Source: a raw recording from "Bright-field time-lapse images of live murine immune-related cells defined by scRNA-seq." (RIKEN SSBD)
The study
The depositors filmed single live mouse cells, isolated each with an automated cell picker and profiled it by single-cell RNA sequencing, which gave its type. One set covers three cell lines (T cell, leukemia, hematopoietic progenitor), the other primary blood CD4+ T, CD8+ T and B cells.

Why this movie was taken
It is one of many recordings pairing a cell's appearance over time with its sequencing-defined type; it was not chosen for an event. This cell was typed as the leukemia line; that the lines were imaged as a mixture is inferred from the file name. No treatment, stimulus or control is recorded; medium, temperature and substrate are unknown. Greyscale bright field, Nikon Ti2-E inverted microscope, 20x objective, one focal plane. There is no fluorescent marker: brightness is optical contrast and depends on focus. 30 frames, 1 min apart, 0 to 29 min. The field is a 32 x 32 µm crop, enlarged 4x (0.08 µm per pixel as shown), with fixed contrast and no averaging. The crop appears re-centred on the cell (inferred), so travel cannot be measured and surroundings may shift. Any other cell in view is of unknown type.

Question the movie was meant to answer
What do the outline, surface and visible interior of this cell look like over 29 min, and do they change?

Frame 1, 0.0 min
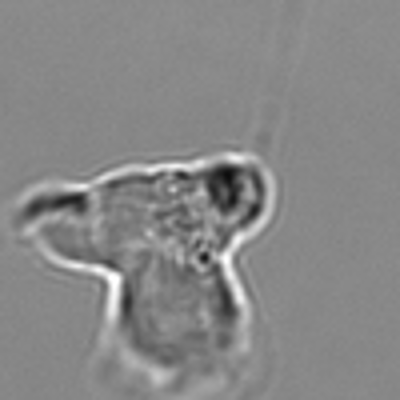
The system is a single living mouse cell, typed by sequencing as the leukemia line, filmed without a label, so its anatomy shows only through refraction at membranes, organelles and thick edges. In blood-lineage cells generally, actin polymerisation pushes protrusions outward, while myosin contraction of the cortex rounds or retracts regions that lose support. Suspended leukemia cells are often near-spherical, and adhesion lets them spread into irregular shapes. The recording asks how far this cell remodels its outline and interior over 29 min without any recorded stimulus.

At the start the cell is strongly non-round, roughly 20 µm across, which suggests it is attached and its cortex is unevenly loaded. It extends a tapering process to one side, a rounded knob on the opposite side and a broad lobe below, with concave edges between them that suggest tension between extensions. The lobe's far margin is blurred, so it probably thins or leaves the focal plane. Granules and probable vesicles crowd the junction between knob and lobe, including one compact, highly refractile body; the lobe and tapered side are smoother. No nucleus can be identified confidently. A second overlapping cell contributing the lobe cannot be excluded, and one frame cannot tell which extensions are advancing.

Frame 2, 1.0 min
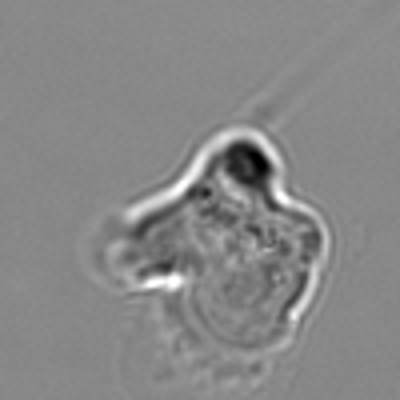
The cell is remodelling fast, reshaping much of its outline within a minute, which argues for an active, fluid actomyosin cortex rather than a fixed spread shape. The tapering process has become a shorter, blunt lobe with a blurred end, through retraction, lifting out of focus, or both. On the opposite flank the cell now bulges outward, and the knob sits between the two on narrower shoulders, its contents darker and more compact, consistent with cortical squeezing or a change in height.

Below the body, a faint, granular skirt resembles a thin lamella. Together with the thick knob this hints at front-rear polarity, the knob perhaps acting as a uropod (the contractile rear of motile leukocytes). A faint strand leaving the knob, overlooked earlier, has swung with it and could be a trailing tether, though travel cannot be checked. Granules spread between knob and body, bordering a smooth, rounded contour about 8 µm across, possibly the nucleus. A second cell remains possible.

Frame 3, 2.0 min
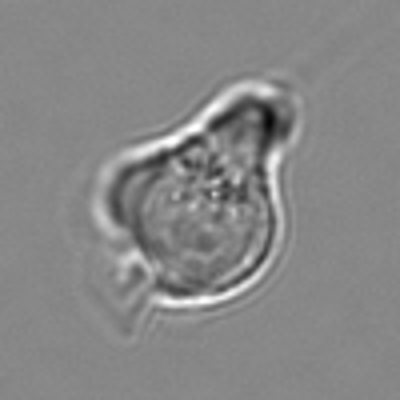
The cell has withdrawn most of its thin skirt and gathered into a thicker, rounder body, suggesting that cortical contraction is outpacing spreading along this margin. The lower edge is now a smooth, sharply refracting arc, and only a small, pointed veil remains beside it. If the skirt was a leading lamella, that front was short-lived or has shifted sideways. The neighbouring lobe has become a smooth crescent largely free of granules, which could be a bleb-like bulge or a blunt actin-filled pseudopod.

The knob has lengthened into a blunt neck and lost its dark core, so that core was probably a focus or height effect rather than compacted contents. Granules now cluster between the neck and a clearer rounded contour about 10 µm across, strengthening its reading as the nucleus. Organelles behind the nucleus are typical of crawling leukocytes, so the neck may still be a uropod. The more continuous outline makes a second cell less likely.

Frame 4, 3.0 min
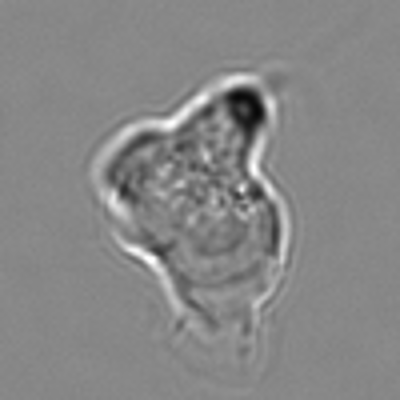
The cell has spread again, pushing a broad, thin sheet out opposite the knob and lengthening from about 20 to 25 µm in a minute. The previously smooth lower arc now opens into a faint-edged veil with short dark streaks, probably folds or ribs in an actin-driven lamella. Its return on the side away from the knob, after the earlier skirt withdrew, supports a front-rear axis with repeated protrusion and retraction, though actual travel remains unmeasurable.

The knob has tapered and its tip is again a compact, ring-like dark spot, consistent with a thick, rounded uropod, although focus could contribute. Granules now extend into the side lobe that was clear a minute ago, so cytoplasm has probably flowed in, whether it began as a bleb or a pseudopod. The 10 µm contour I favoured as the nucleus has not persisted clearly; it may have been the edge of the rounded body, leaving the nucleus uncertain.

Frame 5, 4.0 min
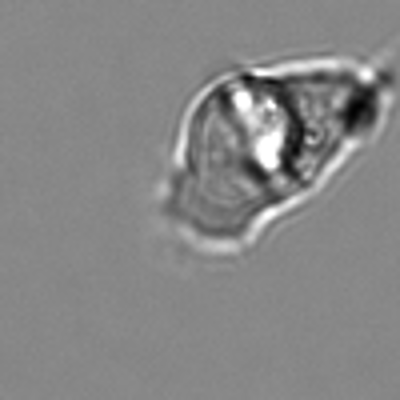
The cell has contracted sharply, shortening from about 25 to 20 µm and narrowing as it withdraws both the thin veil and the side lobe, leaving a compact wedge. The loss of footprint probably reflects myosin-driven contraction and detachment at the front, with displaced cytoplasm adding height. A new, intensely refractile band bordered by dark edges crosses the mid-body, consistent with a thick ridge or surface fold acting as a lens; large fluid-filled vesicles or another cell lying on top remain possible.

The dark knob persists at the narrow end, with granules packed between it and the band, while the opposite end is smoother and keeps only a small, blurred fringe. This supports a stable uropod-like rear despite an unstable front. The strand beyond the knob persists too, strengthening the tether reading; recoil toward that anchor is possible. The cell also sits off-centre toward the knob side, but re-centring prevents calling this migration.

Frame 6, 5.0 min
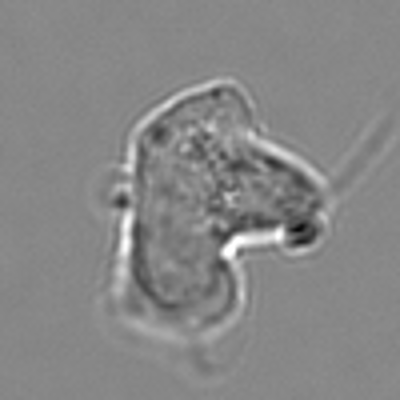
The cell has spread again within a minute, reopening from the compact wedge into a broad front, about 20 µm wide, set across a tapered rear. The refractile band has vanished as the body widened, which favours a temporary ridge or fold in a thickened cell over stable vesicles or a second cell on top. Contracted cytoplasm has probably flattened back out as new actin pushed the margin and cortical tension eased.

Granules now spread through the rear and the junction, leaving the lower front smoother, with a faint veil at its far end. The dark knob remains at one corner of the rear, supporting lasting polarity, while the sharp notch between rear and lower lobe may mark local cortical tension. A small bud on the front margin could be a bleb or a short protrusion.

The strand now shows two straight edges and joins the rear beside the knob, consistent with an attached tether or retraction fibre, though defocus may double its outline. No nucleus is clearly resolved.

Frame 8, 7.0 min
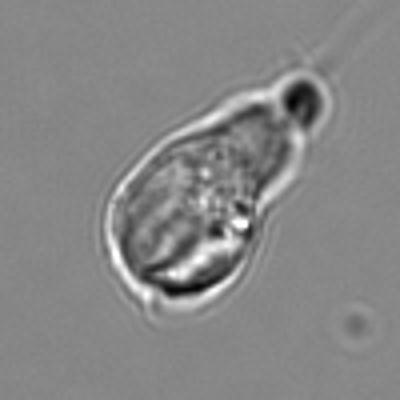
The cell has gone through another spread-and-contract cycle, first throwing out a thin, fan-like veil opposite the rear at 6 min, then withdrawing it by 7 min into a compact, pear-shaped body. As the veil and upper lobe disappear, a refractile band returns, now nearer the front. Its recurrence with a smaller footprint strengthens the reading of a ridge or fold in thickened cytoplasm, since the cortex probably contracts faster than its surface can be smoothed. A bright body at the band's end could be a vesicle or part of the same fold.

The knob flattens into the rear corner while the cell is spread, then rounds up behind a narrow neck, as expected if local contraction squeezes a uropod. It now lies in line with the strand, consistent with a rear tether under tension. Granules stay between knob and smoother front, so polarity outlasts these reversals. The sharp notch and small bud seen at 5 min have gone, making both transient.

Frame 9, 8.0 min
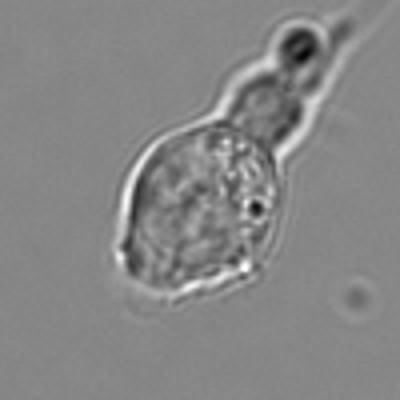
The cell has stretched along its axis while constricting its rear, so contraction is now squeezing locally rather than shrinking the whole footprint. Knob to front has grown from about 22 to 25 µm, and the rear is pinched into a knob, a small bead and a larger smooth segment behind a rounded body. Rings of cortical actomyosin could make such waists; stretching of a narrow membrane-bound tail could too.

The band has vanished as the front edge straightened between two bright corners, perhaps adhesion points, with a faint veil at one side. That again fits a fold being taken up as the front advances.

Granules stay behind the waist, crowding the body's rear and one flank around a mottled region that may hold the nucleus. A dark, round body among them could be the earlier bright one at a different focus.

The strand passes beside the knob toward the segments below, so my view of the knob as lying at the end of a tensed tether now looks doubtful.

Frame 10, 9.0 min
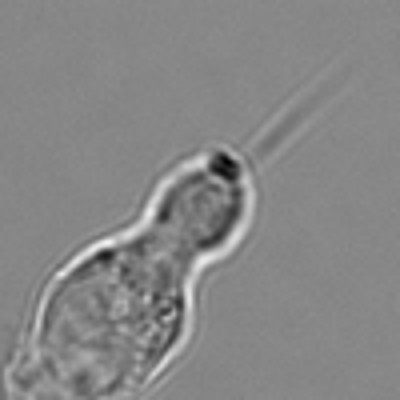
The cell is reshaping its rear from a chain of beads into one rounded bulb, so the tail is probably being gathered up by cortical tension and contraction. The small bead is no longer separate, and the knob has shrunk from a protruding sphere to a dark cap on the smooth segment's end, through absorption or tilting over it. A waist about 5 µm wide still separates bulb from body, so this constriction outlasts the others, consistent with a contractile ring or a standing uropod neck.

Granules now reach into the waist, but the bulb stays clear, suggesting that organelles are held forward of it. The dark round body is no longer distinct.

The strand lies straight along the cell's axis and meets the rear beside the cap, reviving the tether reading I doubted at 8 min. At least 26 µm of cell is visible, but the front leaves the crop, so neither its protrusion nor travel can be judged.

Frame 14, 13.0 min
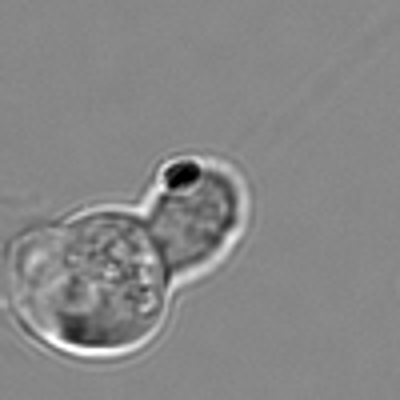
The cell has kept its bulbous rear while its front repeatedly redirected, then collapsed into a rounded body. A broad, angular front at 10 min gave way to a veil on one flank at 11 min, and by 12 min the body had stretched out to the opposite side, drawing a narrow process. By 13 min these extensions were gone and the body was nearly spherical, about 12 µm across, probably because cortical contraction followed loss of front adhesion.

The neck stays about 6-7 µm wide, so the sharp arc now crossing it probably marks the rounded body bulging against or over the bulb, not cytokinesis. A separate cell is less likely, since the contents looked continuous at 12 min. Granules still mostly stop at the neck; the smooth zone ahead of them at 12 min may have been the nucleus.

The dark knob has moved to the bulb's flank and enlarged, so my suggestion of absorption looks wrong; an adherent particle is possible. The strand has faded but still meets the bulb's rear pole and has kept its direction within about two degrees since 9 min, while the knob moved away and the front swung round. It therefore belongs to the bulb rather than the knob, which supports a tether at the rear. A small round spot at its root at 10 min could be a swelling on it or a drifting particle.

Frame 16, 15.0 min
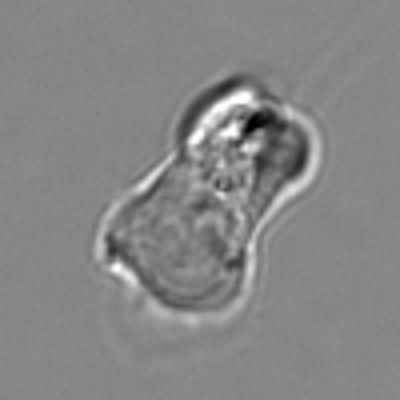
The cell has reopened its rounded body into a new front, then carried its granular contents up against its rear bulb within two minutes. At 14 min the body pushed out a blurred, rippled margin, probably actin-driven ruffles, facing a different way from the earlier front. By 15 min this had withdrawn to a smooth edge with a faint veil.

The neck stayed near 6-7 µm at 14 min; by 15 min the cell is about 9 µm across there. Either contraction at the neck has eased, or body cytoplasm has rolled over part of the bulb, since a clear crescent of bulb still shows beside the granules. One focal plane cannot separate the two, so relaxation is only possible. The sharp arc faded first, supporting one continuous cell with a bulging body over separate cells.

Granules now crowd up beside the knob, probably carried by cytoplasm flowing rearward, though the narrow visible part of the bulb remains mostly clear. A thick, refractile lobe has swollen next to them; it could be a bleb or body cytoplasm riding over the bulb. The smooth front contains curved contours that may outline the nucleus, but they also parallel the cell edge, so optical fringes are possible.

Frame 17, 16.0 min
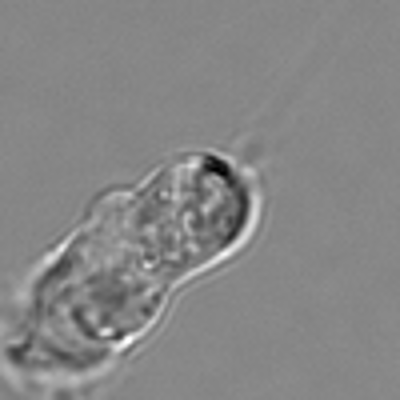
The cell has stretched along its axis and merged bulb and body into one granular column, so cytoplasm is now moving freely through the relaxed neck. It has lengthened from about 20 to 25 µm, while the thick side lobe and its refractile band have vanished. Their loss fits contracted cytoplasm being drawn out as the front advances, though the front reaches the crop edge with a blurred, ruffled margin and a dark pointed corner, so its full extent is unseen. A low blister on the flank could be a small bleb or a remnant of the lobe.

Granules now fill the bulb almost to the rear edge, so my idea that organelles are held out of it was wrong. The knob has flattened into a dark cap on the rear pole, weakening the adherent-particle reading. The strand stays faint but still leaves the rear close to the cap, with a small dark bead at its root, which supports a trailing tether without proving attachment. A rounded contour about 7 µm across near the front may be the nucleus.

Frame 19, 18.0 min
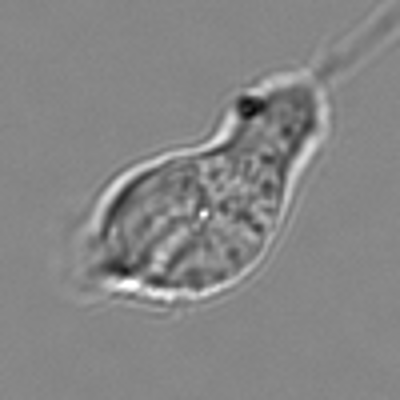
The cell briefly split its front into competing protrusions, then gathered them into one body. At 17 min it spread a thin, rippled sheet to one side and a thick, smooth-edged lobe to the other, its tip nearly free of granules. The sheet was probably driven by actin; the lobe could be a bleb or a pseudopod. By 18 min both had been absorbed into a pear-shaped body about 13 µm wide, with only a blurred fringe at the front. Refractile streaks return there, again fitting folds in a contracting surface.

The rear has narrowed again to about 6 µm, probably by renewed cortical contraction, and granules fill the junction while fewer reach the tip. The strand now flares from the rear tip itself, strengthening the tether reading, but the knob sits about 6 µm away on the flank. They are therefore probably separate structures, and a particle carried on the surface is plausible again. The 7 µm contour has not persisted, leaving the nucleus unresolved.

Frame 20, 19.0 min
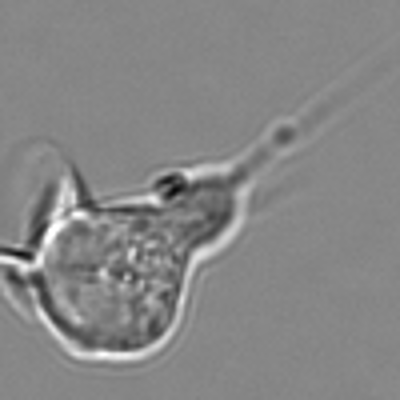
The cell has drawn out both ends at once, pulling its rear into a thin tail while a thin, folded front spreads beyond a rounded body about 12 µm across. The tail tapers smoothly into the strand and carries a small bead about 5 µm from its root. This is the best evidence yet for a real membrane tether: stretched membrane tubes often bead as tension pulls residual cytoplasm into droplets, though a trapped vesicle would look similar. The knob stays on the flank, clear of the tail, supporting the two being separate.

At the front, a smooth, faint-edged sheet and a sharp ridge leaving the crop replace the blurred fringe, probably an actin-driven lamella stiffened by folds. The bright arc behind them may be where thick body meets thin sheet; contact with a neighbour is possible. The straightened flank between sheet and knob suggests tension along the cortex.

Granules gather in the rearward half, leaving a smoother forward region that may hold the nucleus, so polarity survives.

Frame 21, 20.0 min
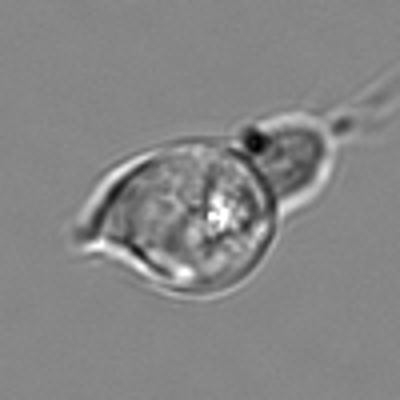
The cell has pulled in its front and rounded up again. The thin sheet and sharp ridge are gone, leaving a swollen body about 12 µm wide that narrows to a short, blurred point. Cortical contraction after loss of front support probably drove this, and the dark-and-bright streaks along the tapering flanks fit membrane folded as the front withdrew.

The rear has re-formed as a bulb about 6 µm across, behind a sharp arc like that at 13 min. The arc's return with the compact body again suggests a thick body bulging against or over its tail, rather than division.

The bead now sits just over 1 µm from the bulb, so the tail root has probably been drawn in, or the bead has slid inward; the strand persists beyond it, fitting a tether. The knob stays near the neck, still apart from it.

A brilliant cluster among the rearward granules may be vesicles gathered in deeper cytoplasm, though lensing by the thickened body could brighten it. The nucleus remains unresolved.

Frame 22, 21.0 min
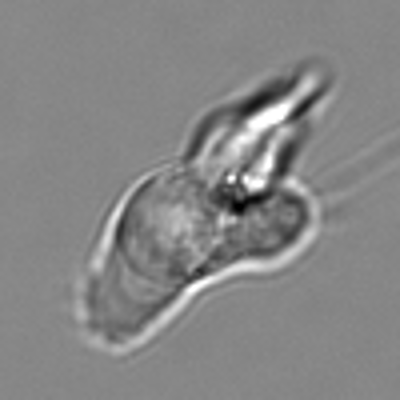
The cell has gone from a rounded body to protruding in two directions at once, so protrusion is no longer confined to its presumed front. Where it narrowed to a point, a smooth, blunt lobe now extends about 5 µm past a curved internal contour. That contour could be nuclear, or a remnant of the old cortex left inside a bleb, as blebs elsewhere can leave; an actin-filled pseudopod is also possible.

From the flank beside the knob, a pleated, tapering structure about 12 µm long now points rearward. Its parallel, intensely refractile streaks suggest a raised, folded sheet, probably actin-supported, rather than a smooth bleb, though an overlapping neighbour cannot be excluded.

The sharp arc has gone and granular cytoplasm runs through the widened neck into the bulb, again favouring one continuous cell. The knob cannot be separated from dark material at the fold's base. The strand persists but the bead is no longer distinct, consistent with absorption or defocus.

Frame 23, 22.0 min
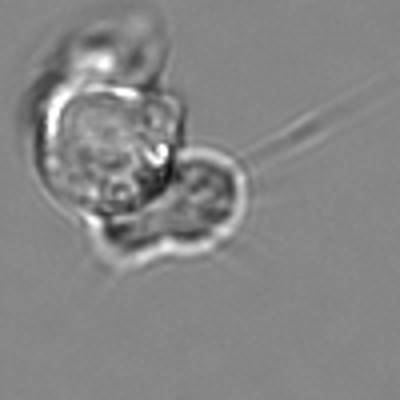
The cell has abandoned the blunt lobe at its presumed front and shifted its bulk toward the flank that carried the pleated fold, so its axis has turned within a minute. Cortical contraction probably drove cytoplasm out of the lobe while weaker adhesion let the body swing. The pleats are gone; a blurred lobe about 7 µm wide now protrudes beyond a rounded body some 11 µm across. Its blur suggests a part raised above the focal plane, perhaps the reshaped fold or a new protrusion; an overlapping neighbour remains possible.

The sharp arc is back, with the thick body apparently bulging over the flatter, granular rear segment, which probably stays attached. Several short, fine lines now radiate from this segment's outer edge, on the side the body has just left. They are probably retraction fibres, membrane strands still stuck to the substrate where the margin pulled away. Bright and dark material at the junction may include the knob. A ring-like body among the rearward granules could be a vesicle.

The strand again carries a swelling, now drawn out to about 3 µm long and lying nearly 6 µm from the rear, so defocus or sliding now explains the bead's absence at 21 min better than absorption.

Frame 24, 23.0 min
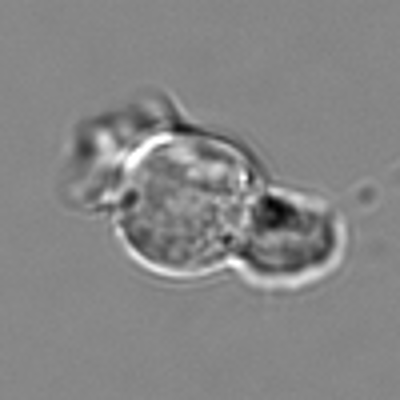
The cell has realigned into one axis, with ruffled front, round body and rear bulb now in line, so the swing at 22 min was a brief detour. The rear segment that ran beneath the body has shortened from about 12 to 8 µm, probably as cortical tension gathered it up while the body rolled or slid back in line. The sharp arc has given way to a granular neck about 7 µm wide, again favouring one continuous cell. The fine fibres beside the rear are fainter but still present.

The front lobe has widened into a folded, blurred fringe across the body's far end, more like actin-driven ruffles than a bleb. A smooth flank runs from it to the neck, making a neighbour less likely. The body, about 11 µm across, is finely mottled with granules toward the neck; a nucleus may fill much of it, but no envelope is resolved.

A compact dark spot beside the neck is probably the knob, distinct again. A bead lies 2-3 µm from the bulb, in line with a now faint strand, consistent with sliding or a shortening tether. It is round with its own halo, like the free particle beside the cell at 7-8 min, so debris drifting past is also possible.

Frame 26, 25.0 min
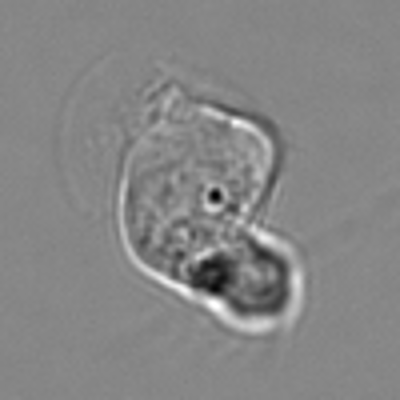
The cell has replaced its folded front with a broad, very thin sheet and flattened behind it, so this is withdrawal followed by renewed spreading. By 24 min the ruffles had shrunk to a faint fringe beside a thick, strongly refractile shoulder, probably as contraction heaped up the body. By 25 min that shoulder had thinned, the body had widened to about 12 by 15 µm, and a faint arc now lies some 5 µm beyond it, probably the edge of an actin-driven lamella, though an optical fringe is possible. A small folded tuft remains at its base.

The body has turned by roughly 40° around the bulb, which stays thick and refractile, so the rear remains distinct while the front redirects. Fine fibres now fan from the rear side of bulb and body, and the strand, though faint, keeps its direction of about 30°. Together they suggest the bulb is held to the substrate and acts as a pivot.

Granules still gather toward the neck. Between 24 and 25 min a sharp dark body with a bright ring stays 7-8 µm from the bulb, turning only about 7° around it while the body outline swings about 35°. It therefore lagged behind the outline rather than streaming inward; it is probably a vesicle or droplet, though a surface particle remains possible. Dark material persists at the neck, so identifying the knob is now uncertain.

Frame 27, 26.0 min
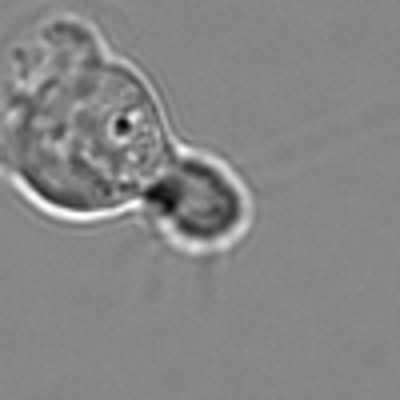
The cell has elongated again and brought its body back toward line with the rear bulb, undoing most of the turn seen a minute ago. At least 23 µm is now visible, with the front leaving the crop. A mottled, rough-edged lobe extends past the rounded body on the side where the thin sheet had spread. Cytoplasm has probably flowed into the area the sheet opened, although the sheet could instead have folded into ruffles; its faint arc can no longer be followed.

The neck has tightened slightly to about 6 µm, and a sharper notch makes the bulb more distinct, consistent with renewed cortical contraction at the rear. The dark body is now about 9 µm from the bulb's centre, up from 7-8 µm, so it has moved forward with the body contents, favouring an internal vesicle or droplet. Granules still gather between it and the neck. Dark material persists at the notch, possibly the knob.

About five fine, roughly straight fibres now fan from the bulb and neck across the side the body swung away from, while the older strand is faint but still leaves the rear pole. This is what retraction fibres look like behind other adherent cells, and it suggests that the rear is held at several points rather than by a single tether. The cell's off-centre position cannot be read as travel.

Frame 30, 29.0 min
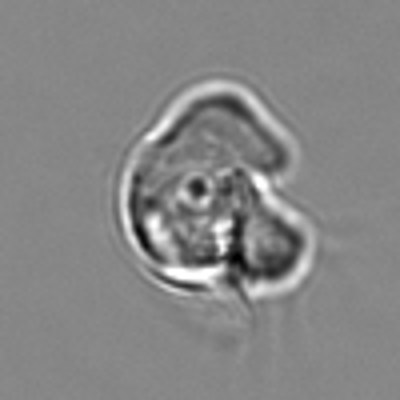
The cell ends the recording as it began, cycling between spreading and contraction. At 27 min its rough lobe was replaced by a broad, smooth-edged front. By 28 min this had given way to a granular veil on one side and a smaller lobe opposite, while refractile ridges crossed the narrowed body, fitting folds in a laterally squeezed surface. By 29 min the cell had contracted to about 15 by 18 µm, with a thick lobe, nearly granule-free and hooked toward the rear; a bleb or blunt pseudopod is possible.

The bulb persists throughout, so rear identity outlasts front direction, although the cleft beside it deepens as the body folds against it. The dark body, unclear at 28 min, is distinct again among the granules about 7 µm from the bulb's centre, so its forward shift at 26 min was temporary; an internal vesicle or droplet still fits best. Dark material stays in the cleft, possibly the knob or simply a fold.

The fan of fine fibres remains around the bulb at every minute, and a darker thread now leaves the cleft. The original strand can be followed faintly to 28 min but not securely at 29 min, so it has detached, broken or gone out of focus. Several retraction fibres holding the rear explain this better than a single tether. No division occurred, and the nucleus was never securely resolved.

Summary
This leukemia-line cell behaves as a continuously remodelling, polarised cell. Probably, actin pushes sheets, ruffles and lobes outward, while myosin contraction of the cortex gathers them back. The front opened and collapsed within a minute or two: a thin veil at 3 min, a compact wedge at 4, a broad front at 5, a near-spherical body about 12 µm across at 13, and re-protrusion at 14. Leaving out the faintest veils, the outlined area stayed near 226 ± 15 µm² while its shape overlapped by only about 70% from one minute to the next, so the cell mostly redistributed itself rather than growing or shrinking. Refractile ridges usually appeared as the footprint shrank (4, 7, 18, 20 min), fitting folds in thickened cytoplasm. The rear lasted longer: a tapered end with a dark knob early on, a rounded bulb from about 9 min. Its neck was mostly 5–7 µm wide but disappeared at 15–16 min, when granules filled the bulb. A faint strand left the rear almost throughout, and from 22 min fine fibres fanned from it, so the rear was probably held to the substrate while the body swung around it. At 21 min the cell protruded from front and flank together, and its axis swung at 22 and 25. It ended compact, with a hooked lobe, at 29 min. No division or death was seen, and travel could not be measured.

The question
The movie answers this partly. It is clear on outline and surface: both change strongly, usually within each one-minute interval, between elongated, lobed and rounded forms (0, 5, 15, 21 and 29 min). This is not a fixed trait of the line: of two other recorded leukemia-line cells, one remodelled as much and the other stayed round for 29 min. The surface alternates between smooth edges, faint veils (3, 25 min), ruffles (14, 23 min) and pleats (21 min). The interior is only partly answered. Granules are visible in most frames, mainly between rear and body, but they shift, reaching the bulb at 15–16 min; a ringed dark body is distinct at 24–27 and 29 min, 7–9 µm from the bulb's centre, and similar dark spots appear earlier. The nucleus is never securely resolved, since candidate contours did not persist. One focal plane cannot separate height from content, and the front sometimes left the crop.

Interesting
1. The bulbous rear outlasts repeated front redirection. From 9 to 14 min the strand held its direction within about two degrees while the front pointed several ways. This could mean a stable, anchored uropod-like domain sets polarity while the front explores. I am moderately confident of the persistence, less of uropod identity. Live myosin II and ezrin or CD44 reporters, with ROCK or myosin inhibition, would test it; an uncropped field would show whether the bulb trails during travel.

2. The cell raised a pleated fold about 12 µm long from its flank within a minute (20–21 min), then lost it by 22. It could be an actin-supported ruffle holding surplus membrane, perhaps linked to macropinocytosis. Confidence is low to moderate; an overlapping neighbour is not excluded. LifeAct with fast volumetric imaging, plus fluid-phase dextran uptake, would test this.

3. Fine fibres mark the rear. One strand is traceable from 0 to 28 min, with a bead on or near it at 10, 16, 19, 20 and 23 min and a drawn-out swelling at 22; about four to six more fan out from 22 min onward, after the body swung away from that side. They could be retraction fibres, which in other cells swell locally under membrane tension [PMC9950420]. Confidence is moderate for fibres attached at the rear, low for the bead, because a similar free particle drifted beside the cell at 7–8 min. A membrane dye, faster imaging and laser cutting to look for recoil would test it.

